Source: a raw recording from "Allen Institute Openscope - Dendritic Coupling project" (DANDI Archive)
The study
Awake head-fixed mice, free to run on a wheel, watch Gabor-patch sequences and natural movies made familiar beforehand, whose patterns are violated in later sessions. A dual-beam two-photon mesoscope images two depths of visual cortex at once, to ask whether coupling between apical dendrites and somata depends on how well input matches prediction.

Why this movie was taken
It is one excerpt of many recordings, not chosen for its content. Female mouse 621603 (Rbp4-Cre;Camk2a-tTA;Ai93, 174 days), posteromedial visual area, GCaMP6f in layer 5 pyramidal neurons (brighter when calcium rises). Left panel: nominal 25 µm, aimed at apical dendrites; right: nominal 265 µm, aimed at cell bodies. A bright cell can ghost at the same spot in the other panel. 'Fixed' Gabor block throughout: four 0.3 s images then 0.3 s blank, every 1.5 s; surprise sequences at 7.9-13.6 and 36.4-40.6 s. Recorded mean running speed is 0 throughout. The clip lasts 44.41 s: 160 frames, each averaging 3 raw frames (10.7 Hz), about 0.28 s apart, so faster changes are blurred. Motion-corrected and denoised by the authors; fixed contrast set separately per panel, so brightness cannot be compared between them. Scale not recorded; view may be rotated or mirrored.

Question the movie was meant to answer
Does fluorescence in either plane change over time, where, and does any change relate to regular or surprise sequences or to the other plane?

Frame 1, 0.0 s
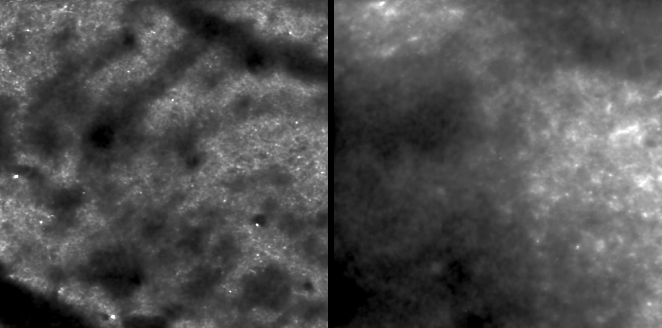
Layer 5 pyramidal neurons of the posteromedial visual area, a higher visual area, are at rest in a stationary mouse, and their GCaMP6f reports calcium in two slices of the same tissue. Each neuron normally sends an apical dendrite to layer 1, where its tuft collects largely feedback input, while basal dendrites and the soma receive more local and feedforward drive. From other work, somatic spikes can propagate back up the trunk, and strong tuft input can trigger dendritic calcium spikes that promote bursting. The experiment asks whether this exchange changes when a familiar Gabor sequence is violated.

In the superficial plane, tuft branches, cut across by the thin optical section, form a dense granular neuropil with a few bright puncta, interrupted by unlabelled blood vessels and their shadows. The deeper plane shows diffuse neuropil and short, bright process-like segments, with no clear labelled somata. It probably cuts dendrites above most layer 5 cell bodies, although out-of-focus fluorescence could hide some. Its large dim territory may lie beneath absorbing vessels or hold less labelled tissue.

One frame cannot separate raised calcium from strong indicator expression, so the brightest segments and puncta serve only as a baseline before the surprise sequences.

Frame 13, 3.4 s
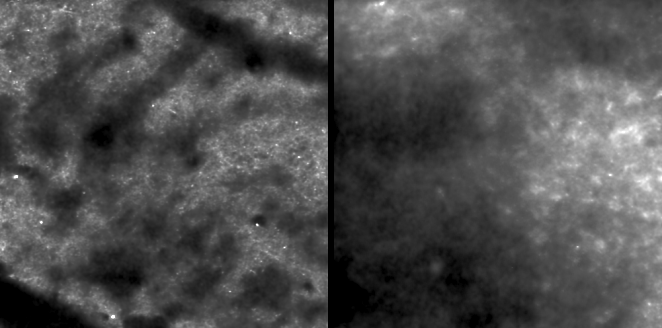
During familiar sequences, the layer 5 arbor shows sparse, local activity rather than a population-wide response. In the tuft plane, a few puncta brighten or fade independently. One near the middle of the tissue lights at 2.8 s and is dim by 3.4 s, when another punctum and a short process-like segment stand out beside the central vessel shadow. These are probably calcium rises in individual spines, short branches or axonal boutons, since neighbouring neuropil barely changes.

The clearest event is deep: a profile near the lower tissue corner brightens abruptly at 1.1 s, peaks at 1.4 s and is back near baseline by 2.0 s, a rise and decay that fit a GCaMP6f transient from a short spike burst. A bright deep profile toward the tissue edge also swells briefly at 2.2 s. One punctum within the bright neuropil strengthens by about 1.7 s and stays bright; the lasting signal suggests repeated activity, although small axial shifts could also bring so tiny a structure into focus. Neither plane visibly pulses with the 1.5 s sequence, and no punctum clearly matches across depths, so these frames show no sign of coupling.

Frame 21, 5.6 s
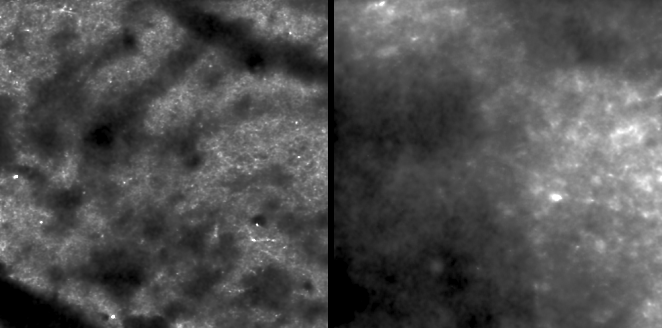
Individual layer 5 neurons now produce brief calcium events in both planes. In the deeper plane, a small process in the upper bright neuropil rises by 4.2 s, peaks around 4.5 s and fades by 5.3 s, a time course that fits a GCaMP6f transient. A larger profile in the other bright territory then rises, clearly by 5.3 s, and is strongest at 5.6 s. It is compact and about as large as the layer 5 cell bodies resolved in another mouse of this study, so it may be a high-lying soma or an obliquely cut apical trunk carrying calcium from a spike burst.

At 5.6 s, several thin tuft segments also light up together, scattered over a wide part of the plane rather than along one line. They lie to the side of the bright deep profile, and the tuft plane does not change at its matching spot, so they are not its ghost. They could be branches of one spreading tuft, perhaps the same neuron's, or of several co-active cells; one coincidence cannot decide. Back-propagation takes milliseconds, so frame order cannot reveal direction. All of this precedes the first surprise.

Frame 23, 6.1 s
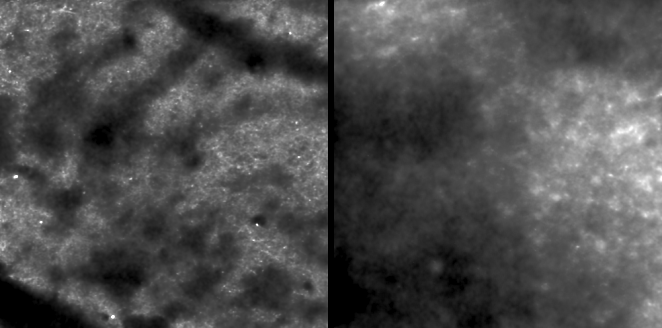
The active layer 5 dendrites are returning to rest, as calcium is pumped out or taken into internal stores and GCaMP6f releases its bound ions. The bright profile in the deeper plane loses most of its extra signal by 5.9 s and is only slightly above its surroundings at 6.1 s. Neighbouring structures keep their brightness and position, so this looks like a real calcium transient ending rather than tissue leaving focus. The quick decline fits a brief spike or short burst that did not continue.

The tuft segments outlast it slightly: they are still bright at 5.9 s, then largely merge into the neuropil by 6.1 s. If they belong to the same neuron, the tuft may have held calcium longer, as in a dendritic calcium spike. They could equally belong to another cell that fired slightly later, and a one-frame difference cannot decide. With both events over before the first surprise, they show that such activity also occurs during familiar sequences.

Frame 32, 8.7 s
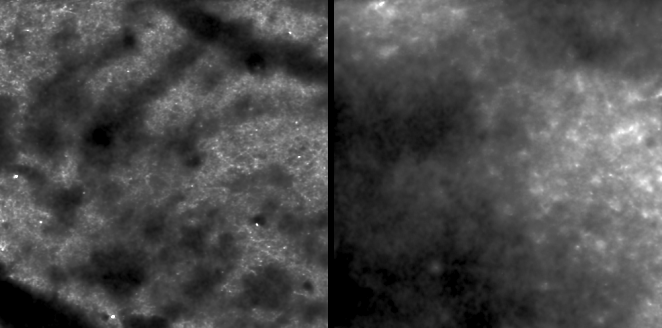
The layer 5 arbor shows no population-wide calcium rise as the surprise block begins at 7.9 s, and its activity remains sparse. In the tuft plane, two puncta in the neuropil below the small central vessel shadow stand out at 7.0-7.3 s, probably as calcium rises in separate spines, boutons or thin branches. Another at the tissue edge is bright by 8.7 s, while a few seen at 6.1 s have faded.

In the deeper plane, a short process in the upper bright neuropil strengthens gradually, is clear by 7.8 s and stays bright at 8.7 s. Its rise precedes the surprise block, so the block cannot have triggered it. Diffuse neuropil signal sinks in both planes, by less than a tenth in the well-labelled tissue, and is lowest near 8.7-8.9 s. The decline started around 6 s, before the block, so it probably reflects background activity easing, though slight axial drift or brain movement could do the same.

In related work with these sequences, the fourth image is replaced (PMC10860604); if so here, the violation would start near 8.8 s, leaving its effect untested.

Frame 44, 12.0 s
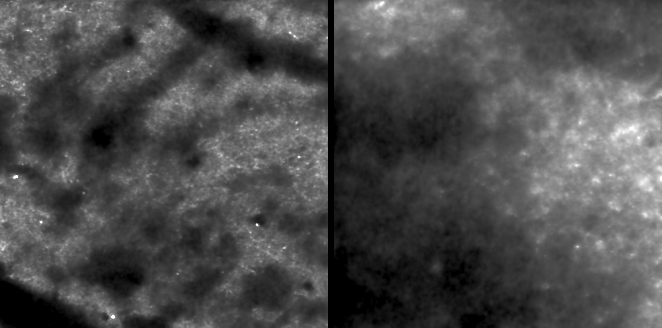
Layer 5 processes keep firing brief, isolated calcium events during the surprise block, with no population response. In the deeper plane, a small profile in the bright neuropil rises at 9.2 s and is back near baseline by 9.8 s. At 10.1-10.3 s, the thin tuft segment beside the lower vessel shadow lights along its length, the same branch that fired at 5.6 s. A second tuft segment from that earlier event joins it, but a third does not, and the deep profile that was bright at 5.6 s stays silent. That deep profile therefore probably belongs to another neuron, since tuft events in layer 5 cells of primary visual cortex nearly always have a somatic partner (PMC6974354).

Other deep structures do flash at the same time: a thin process high on the tissue edge, a profile low on that edge, and a punctum at the margin of the bright territory that peaks at 10.6 s. Most fade by 10.9 s; a further punctum stays up longer. The shared timing hints at a common drive, but nothing shows that any of them share a neuron.

If the fourth image is replaced, violations would fall near 8.8, 10.3 and 11.8 s. The 9.2 s event could follow the first, but the tuft branch is already rising before the second. No structure responds consistently at all three, so spontaneous activity remains equally plausible.

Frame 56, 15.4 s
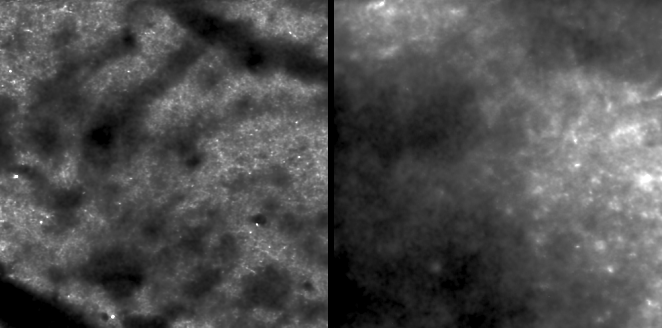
Single layer 5 neurons go on firing as the surprise block ends, and similar events recur once familiar sequences return. In the deeper plane, a compact profile in the bright territory rises at 12.6 s, peaks at 12.8 s and falls by 13.7 s to a small residue, suggesting a short burst; it is large enough to be a high-lying soma as well as a cut trunk. A short tuft segment near the tissue edge lights sharply with it at 12.8 s, but well to its side, so a shared neuron is unproven. A punctum lower in the deep territory lights at 13.1 s, peaks near 13.4 s and is nearly gone by 14.2 s, and a cluster of tuft puncta near the opposite edge brightens at 13.1 s, perhaps along one branch.

If the fourth image is replaced, the 12.6 s event could follow the 11.8 s violation, but the 13.1 s events precede the last, near 13.3 s. At 15.4 s a larger deep profile brightens above its 14.8 s level, about 1.8 s after the block ended. That favours ongoing sparse firing over a surprise-specific response.

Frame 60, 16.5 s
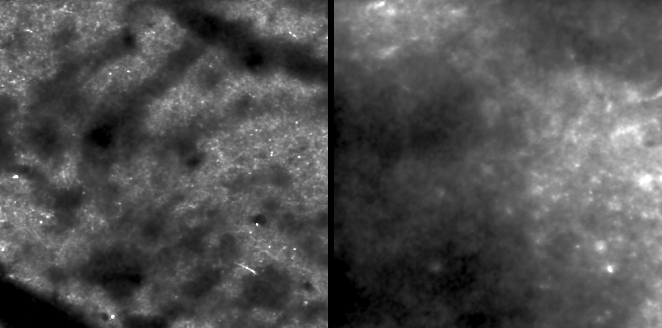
Many layer 5 processes in both planes fire together about two seconds after the surprise block, during familiar sequences. The diffuse neuropil also brightens, by roughly 7% in each plane between about 15 and 16.5 s, so many cells are probably receiving a shared drive.

One group looks like a single neuron seen at two depths. A compact deep profile above the upper margin of the bright territory rises at 15.6 s, peaks at 15.9 s and falls at 16.2 s, and a row of short tuft segments running diagonally close to its lateral position follows the same course. The tuft plane barely changes at the matching spot, so ghosting is unlikely, and tuft branches above a cut trunk would look like this.

The large deep profile from 15.4 s peaks at 15.6 s and keeps a residue. A lower deep profile rises from 15.4 s, peaks at 15.9 s and is still high at 16.5 s, suggesting repeated spikes. At 16.5 s, a thin tuft segment near the lateral position of that lower profile lights along its length, about 0.6 s after the deep peak. That lag is far too long for one back-propagating spike; a later burst reaching the tuft, local dendritic activity or another neuron all remain possible. A weaker deep punctum rises with the segment at 16.2-16.5 s, but no link is shown.

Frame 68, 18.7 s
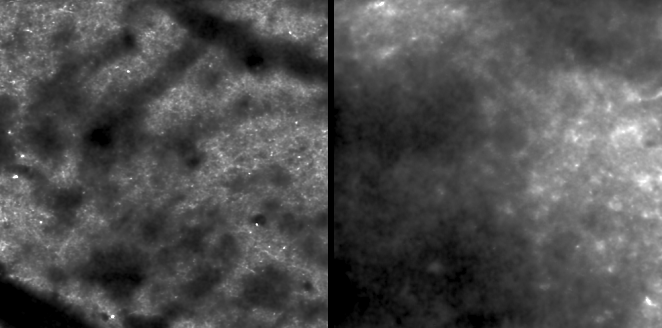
The layer 5 processes active at 16.5 s return toward rest, and different ones become active during the familiar sequences. The tuft segment beside the lower vessel shadow is weaker at 16.8 s and merges into the neuropil by 17.3 s, so calcium is cleared along the whole branch within a second, as expected after one brief event. The lower deep profile behaves differently: it is about half its peak by 17.0 s, pauses, rises slightly again at 18.2 s and is still above baseline at 18.7 s. Nearly three seconds of raised calcium with a second step up is too long for one GCaMP6f transient and supports repeated spikes. The large deep profile also settles a little.

By 18.4 s, a short deep process at the lower tissue corner lights up and remains bright at 18.7 s, at or beside the site of the 1.4 s event. Two tuft puncta near the opposite tissue edge brighten at about the same time, probably spines, boutons or cut branches. Their wide lateral separation rules out ghosting and makes a shared neuron unlikely. With nearly five seconds since the surprise block, ongoing activity is the simplest explanation.

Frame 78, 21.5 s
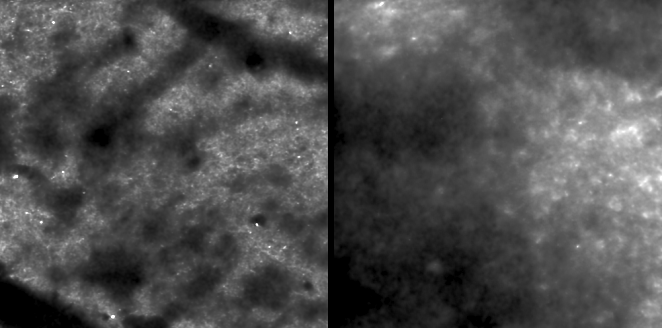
The layer 5 processes that fired near 18.5 s return to rest, and a few others take over as familiar sequences continue. The short deep process at the lower tissue edge has lost nearly all its signal by 19.3 s, fitting one short burst, and the two tuft puncta fade over roughly the same time. A short tuft segment beyond the central vessel shadow lights only at 19.3 s, so its calcium rise was brief.

A deep punctum in the upper bright neuropil then rises at 20.7 s, peaks at 20.9 s and is fading by 21.5 s. At 20.9 s, a thin tuft segment near the opposite edge also lights, leaving scattered puncta by 21.5 s, perhaps where spines or varicosities hold calcium longer. The two lie far apart laterally, so neither is a ghost and a shared neuron is unproven. At 21.5 s, several deep puncta look sharper as the long bright process loses part of its length; a slight focal shift could explain both.

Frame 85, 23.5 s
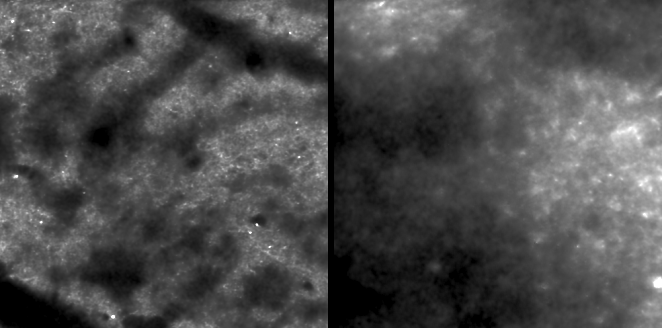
A deep layer 5 structure at the tissue edge fires one of the strongest events so far. It is only a faint patch through 22.9 s, then rises abruptly at 23.2 s and is still very bright at 23.5 s, fitting a burst of spikes that opens voltage-gated calcium channels. Its compact, thick profile suggests a high-lying soma or a cut apical trunk. The edge truncates it and its signal saturates, so its true size and peak are uncertain.

The tuft plane has no bright source at the matching spot, so this is not a ghost. A tuft punctum near the far corner brightens by 23.5 s, but its distance makes a shared neuron unlikely. Higher along the deep edge, a smaller punctum strengthens from about 22.3 s, so its rise began earlier.

The large event comes some 9.6 s after the surprise block, early in a familiar sequence. The same edge site flashed more weakly at 10.3 s, within that block, but other familiar sequences drew no such response, so this firing is not tied to either sequence type. Strong firing here needs no violation and is probably spontaneous.

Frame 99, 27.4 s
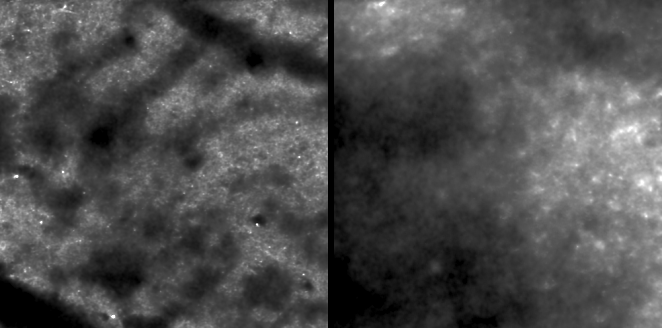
The deep edge structure is recovering from its strong burst as pumps and internal stores remove calcium. It is still very bright at 24.0 s, leaves only a small residue at 24.9 s and is nearly gone by 25.4 s, so firing did not continue. A smaller profile just below it lights at 24.0 s and has faded by 24.9 s, perhaps a branch of the same cell or a neighbour. The deep punctum higher along the edge fades more slowly.

The tuft does not answer this burst with a clear transient. A thin segment running roughly toward the deep event's lateral position is visible before and after it and changes only slightly and slowly, as expected of steady indicator rather than a calcium event. In other work, about 40% of somatic events in layer 5 neurons fade before they reach the tuft (PMC6974354), though here the neuron's tuft may simply lie outside the view.

At the opposite tuft corner, a branched process stays visible near its resting level, with only its tip slightly brighter at 27.4 s. A few scattered tuft puncta flash at 25.1, 26.5 and 27.4 s. The arbor is otherwise quiet during these familiar sequences.

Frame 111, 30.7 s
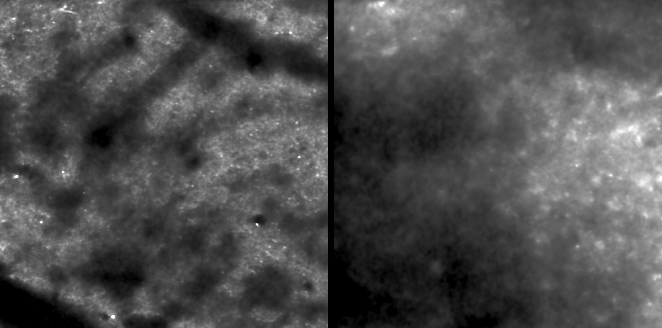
A branched layer 5 process in the tuft plane, the one near the corner that had stayed faintly visible at rest, now fires strongly. Several connected segments light together at 29.3 s, are brightest at 29.6 s, still bright at 30.2 s and mostly dim by 30.7 s. Calcium rising along the whole visible branch suggests a dendritic calcium spike or a back-propagating spike burst rather than one synapse. The deep plane brightens at nearly the matching spot at 29.6 s and echoes the shape of the branch point, so that change is probably a ghost. Outer segments that look about as bright leave no deep echo, so a real deep partner cannot be excluded.

Elsewhere in the deep plane, three profiles along the tissue edge fire in turn: one at 29.0 s, gone by 29.6 s; a higher one at 29.6 s, down by 30.2 s; and a lower one just rising at 30.7 s. A deep punctum inside the bright territory also rises by 29.0-29.6 s and then fades. These staggered, brief events occur during familiar sequences, so strong dendritic activation again needs no violation.

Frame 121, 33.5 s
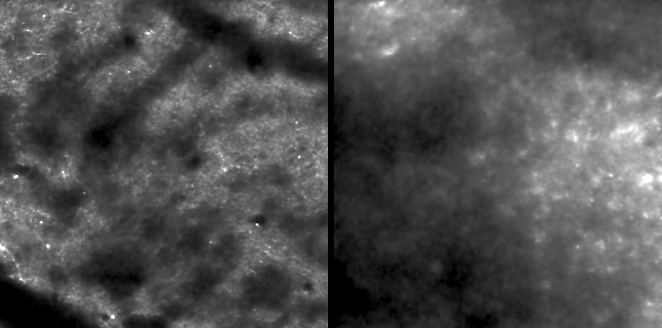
Several layer 5 processes become active together at 33.5 s, after a quiet stretch, while most neuropil stays steady. The lower deep edge profile caught rising at 30.7 s is already dim by 31.3 s, when a short process higher along the edge lights and then fades by 32.1 s. Little fires until 33.0 s, when a punctum near the deep lower corner flashes.

At 33.5 s, a thick deep edge profile brightens abruptly, probably a spike burst in a cut trunk, and a smaller one rises deeper in the bright territory. In the tuft plane, a branch along the lower tissue edge lights with nearby puncta, suggesting calcium throughout a dendrite. These sites lie far apart laterally, so neither is a ghost. A thin tuft segment and a deep process in the upper bright neuropil also brighten, slightly offset, making a shared neuron plausible but unproven.

A familiar sequence starts near 33.4 s, but the one near 31.9 s drew no similar response. Shared network drive or chance overlap is more likely, with no surprise for nearly 20 s.

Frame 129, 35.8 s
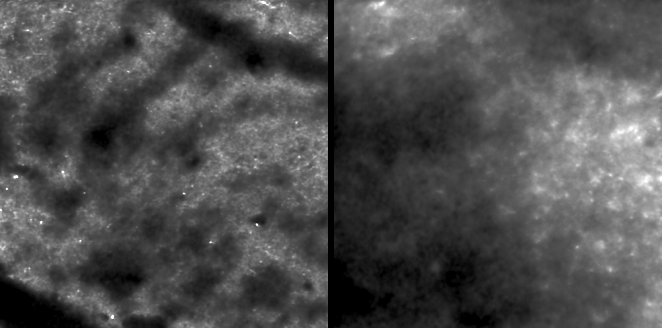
A layer 5 neuron probably fires a spike burst that fills a deep compartment and its tuft with calcium, giving the strongest candidate so far for coupling across depths and the most extensive event yet. The deep profile in the upper bright neuropil, already rising at 33.5 s, is brightest at 33.8-34.1 s, falls through 34.4 s and nears baseline by 34.6-34.9 s. Its core could be an obliquely cut trunk or a high-lying soma. At least four tuft segments rise and peak with it and then fade over a similar time. They lie around its lateral position and differ from it in shape, and some bright segments leave no trace in the deep plane, so a ghost is unlikely; they fit tuft branches spreading above one trunk. Separate, co-active cells remain possible.

Elsewhere, the lower tuft branch is quiet by 34.4 s, while the thick deep edge profile holds its signal until 34.6 s and falls by 34.9 s, perhaps after repeated spikes. A deep punctum at the margin of the bright territory flashes at 34.4-34.6 s. A tuft segment beyond the large vessel behaves unlike the others: it climbs slowly from about 34.0 s, peaks near 35.2 s and is still bright at 35.8 s. Such a long rise suggests repeated bursts or a prolonged dendritic depolarisation, with no deep partner in view.

The familiar sequence starting near 34.9 s draws no comparable burst, and all of this precedes the second surprise block at 36.4 s.

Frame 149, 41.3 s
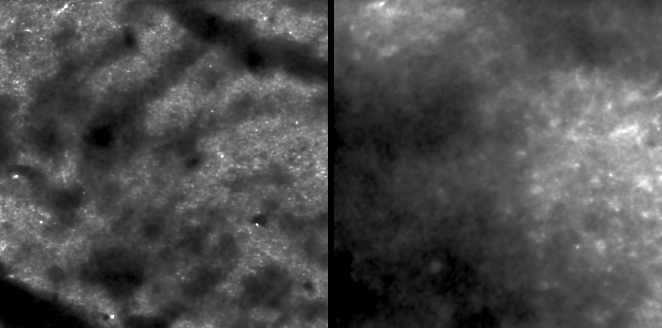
The layer 5 arbor stays sparsely active through the second surprise block, with neither plane responding as a population. The long tuft event beyond the large vessel fades away by about 36.9 s, as do several other tuft puncta lit at 35.8 s. Small tuft puncta toward the lower tissue edge light between 37.7 and 38.8 s and fade by about 39.5 s, and one at the side edge flashes near 40.2 s. In the deeper plane, a punctum near the tissue edge flashes at 36.6 s, and a faint profile in the dim territory gains a bright point at 37.7 s that is gone by 38.5 s; nothing larger fires there.

By 41.3 s, a thin tuft segment near the corner lights along its length, and a punctum beyond the small central vessel shadow brightens. The segment crosses the site of the branch that fired at 29.6 s, but the other arm of that branch stays dark. Either one arm is active alone, or a second process crosses there; no deep process clearly rises with it.

If the fourth image is replaced, violations fall near 37.3, 38.8 and 40.3 s. The 36.6 and 40.2 s flashes precede violations; the 37.7 and 41.3 s events could follow one, but no structure repeats across them. Brief responses may be missed, yet ongoing spontaneous activity explains these events equally well.

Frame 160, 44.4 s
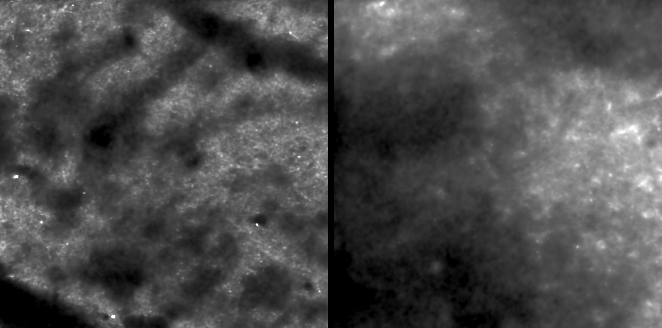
The layer 5 arbor stays sparsely active after the second surprise block, with no rebound or population response as familiar sequences resume. The tuft punctum beyond the small central vessel shadow has already faded by 41.9 s. The thin corner segment is still traceable at 42.5 s and gone by 44.4 s, as calcium is cleared along the branch.

At 44.4 s, a short deep process in the upper part of the bright territory and a tuft punctum some distance to its side both stand out. Neither matches the other's position, so ghosting is unlikely, but the recording ends before their decay could show whether they are transients or share a neuron. In the dim deep territory, faint profiles sharpen slightly from about 43.0 s and persist, which fits a small focal shift better than spiking. The deep plane has produced no strong event since 36.6 s.

Across the clip, both planes show brief, local events, often grouped in shared bouts, but none locks to regular or surprise sequences. The 33.8 s event remains the best, unproven, case for coupling, with the 15.9 s event second.

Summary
Layer 5 pyramidal neurons integrate local input near the soma and largely feedback input in their tufts; from other work, back-propagating spikes and dendritic calcium spikes link the two. GCaMP6f shows sparse, local calcium events in both planes, most over within about a second as calcium is cleared, on a diffuse neuropil signal that drifts slowly by several percent in both planes together. A deep profile and scattered tuft segments brightened at 5.6 s; one of those tuft segments fired again at 10.3 s without that deep profile. Scattered events continued through the first surprise block (7.9-13.6 s). At 15.4-16.5 s many processes fired together, including a deep profile and a row of nearby tuft segments peaking at 15.9 s. A deep edge structure fired strongly at 23.2-23.5 s and was nearly quiet by 25.4 s, with no clear tuft response. A branched tuft process fired at 29.3-30.7 s. The most extensive event came at 33.8 s, when a deep process and tuft segments around it peaked together, probably one neuron's burst; a slower tuft event followed, peaking near 35.2 s. The second surprise block (36.4-40.6 s) brought only small events, and sparse activity continued to the end.

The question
Partly. Fluorescence clearly changes in both planes, in individual puncta, branches and compact profiles (5.6, 12.8, 15.9, 23.5, 29.6 and 33.8 s). No change locks to the 1.5 s sequence in either plane. Events are no more frequent in surprise sequences: they fill 22% of the clip and contain 12% of tuft and 20% of deep event onsets. A few small events could follow violations (9.2, 12.6, 37.7 s), but none repeats across them. With two short blocks and averaged frames, a weak or brief surprise response cannot be excluded. The planes are related: deep and tuft events begin together more often than in time-shifted controls, even when far apart laterally, so shared network drive contributes, and movement could add to it. Coupling within one neuron stays unproven: 33.8 s is the best case and 15.9 s the next; the matching brightening at 29.6 s is probably a ghost. No soma is clearly identified, so this movie cannot test dendrite-soma coupling directly.

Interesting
1. The tuft branch site near the corner behaves differently on two occasions: at 29.6 s the whole visible branch fires, at 41.3 s only one arm or a process crossing it. In primary visual cortex, such branch-specific events are rare in layer 5 tufts, about 3% of transients (PMC6974354), so a second process is a serious alternative. The difference is clear; its cause is uncertain. Sparse labelling could trace both arms to their soma.

2. The deep plane shows no ring-shaped cell bodies, although they are plain at a similar nominal depth in another mouse of this study. It probably samples mostly trunks and oblique branches above the layer 5 somata, but the largest active profiles (5.6, 12.8, 23.5 and 33.8 s) are about soma-sized and some may be high-lying somata. A structural stack through this plane would settle it.

3. A few tuft puncta stay very bright in nearly the same places from 0.0 to 44.4 s, unlike the transient ones. They may be autofluorescent lipofuscin, plausible at 174 days, or structures with high indicator or lasting calcium. Their persistence is clear, their identity a guess. Two-colour emission and excitation at a calcium-insensitive wavelength could distinguish these.

